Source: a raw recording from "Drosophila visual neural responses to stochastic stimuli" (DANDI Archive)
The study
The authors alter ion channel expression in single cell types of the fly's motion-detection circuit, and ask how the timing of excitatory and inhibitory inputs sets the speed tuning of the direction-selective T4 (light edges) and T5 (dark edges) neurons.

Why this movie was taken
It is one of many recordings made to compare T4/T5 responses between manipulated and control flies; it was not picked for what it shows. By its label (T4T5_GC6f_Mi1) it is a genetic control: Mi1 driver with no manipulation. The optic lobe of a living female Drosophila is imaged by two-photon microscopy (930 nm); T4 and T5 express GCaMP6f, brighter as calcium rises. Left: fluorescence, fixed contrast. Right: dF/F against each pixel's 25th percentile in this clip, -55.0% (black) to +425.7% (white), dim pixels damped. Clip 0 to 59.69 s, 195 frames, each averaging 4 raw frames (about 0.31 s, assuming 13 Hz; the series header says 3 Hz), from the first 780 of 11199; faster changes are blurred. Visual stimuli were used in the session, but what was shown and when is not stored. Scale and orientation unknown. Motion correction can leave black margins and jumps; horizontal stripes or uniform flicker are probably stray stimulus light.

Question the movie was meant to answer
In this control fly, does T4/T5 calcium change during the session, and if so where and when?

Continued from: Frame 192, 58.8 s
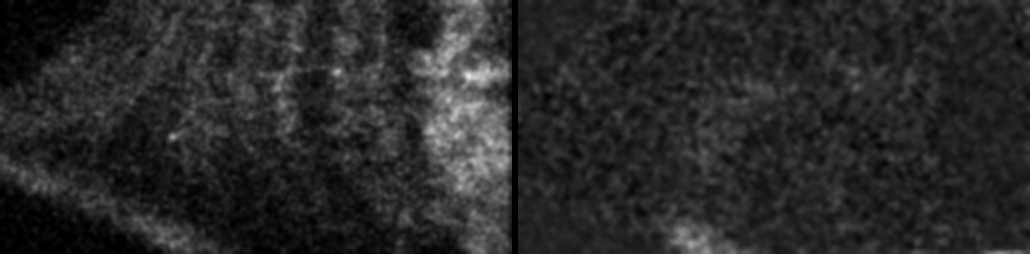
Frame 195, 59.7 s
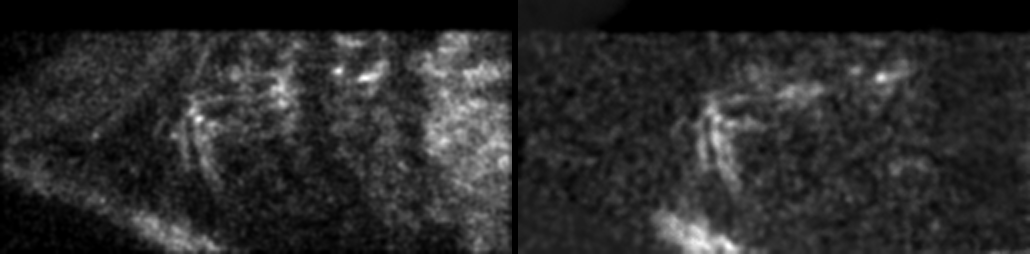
The fifth T4/T5 response has spread from the presumed dendritic band to fibres and terminals, and calcium is still rising in them as the clip ends. The band segment strengthens by 59.1 s, as parallel axons beside it emerge with faint patches in the terminal region. By 59.4 s the axons curve more clearly toward the terminals, and by 59.7 s they branch into brighter middle-depth clumps and a compact terminal near the still-silent cell-body block. Voltage would cross these cells in milliseconds, so the roughly one-second build-up probably reflects growing drive, recruitment of more cells and GCaMP6f accumulation.

The blank margin at the end is a corrected registration jump rather than tissue movement. The active map repeats the first bout closely, stage by stage, about 48 s later, and the stray light is rising both times. The same light edge, in the same direction, is therefore probably being shown again to the same columns. Terminals at two depths suggest more than one lobula plate layer. This control fly shows repeated, local, reversible calcium responses that are almost certainly visual: another control fly has major bouts near 12, 35 and 59 s, matching this fly's first, third and fifth.

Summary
T4 and T5 compare light-edge and dark-edge inputs that differ in position and timing. Their axons carry the resulting direction signal to four lobula plate layers. Here GCaMP6f-labelled cells rested until about 8.6 s, then gave five local calcium responses. Each came while stray stimulus light outside the tissue was changing; the cells were quiet while it was steady, whether bright or dim.

- About 8.6–13.8 s, light rising: the first and broadest. A faint precursor was followed by a presumed dendritic band, curved axons and terminals in all four layers, recruited in a staggered order and then falling almost together.
- About 23.7–28 s, light falling: weaker, in the broad neuropil, fourth-layer terminals and near end of the band, moving toward the upper tissue edge.
- About 32.9–37 s, light rising: strong terminal activity travelled along the second layer, then nearer the cell bodies.
- About 45.8–48.6 s, light falling: short but clear, peaking at 46.2–46.5 s in the broad neuropil, a linking fibre and third-layer terminals, moving the opposite way. A weak band rise lasted to about 51 s.
- From about 58.5 s, light rising: the first pattern repeated, about 48 s later, and axons and terminals were still rising as the clip ended.

The first four recovered to near baseline. Probably, moving light and dark edges drove different columns and layers, and calcium extrusion with GCaMP6f unbinding ended each response. The bright block, probably cell bodies, rose by about a quarter in the first bout and locally in the third, decaying more slowly than most terminals.

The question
Yes. T4/T5 calcium clearly changes in this control fly: 12.3, 34.8, 46.2 and 59.7 s show strong local dF/F in presumed terminals, fibres or dendritic regions, against quiet frames at 0.0 and 21.5 s. Stray light is present, but it is smooth and persists through the quiet periods, so it does not explain these local signals. The responses are almost certainly visual: they follow the light changes, and another control fly has its strongest bouts at about the same times as the first, third and fifth. Tissue movement is small; slight focus changes may alter fine fibres. The movie cannot show the exact stimulus, confirm cell type or layers, or measure direction or speed tuning. It covers one fly and about 7% of the recording, so it says nothing about the manipulation.

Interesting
1. Light and dark edges drive different dendritic regions. The band's far end responded only when light rose and the broad neuropil only when it fell, as expected for T4 and T5 dendrites. The band's near end responded to falling light, which does not fit a purely T4 band. Confidence: moderate for the polarity, low to moderate for the identity. Test: T4- or T5-specific drivers with light and dark edges.

2. Opposite travel goes with different layers. The two dark-edge responses moved in opposite directions across the tissue and favoured the fourth and third terminal layers, which in other work prefer downward and upward motion (PMC5582866). Confidence: moderate for the pattern, low to moderate for the layer names. Test: map direction tuning per terminal against the stimulus record.

3. The same response returns. The first bout's map reappears about 48 s later (correlation about 0.85), so these cells respond reproducibly to what is probably the same edge. Confidence: high for the repeat, moderate for the cause. Test: align the rest of the recording at this interval.

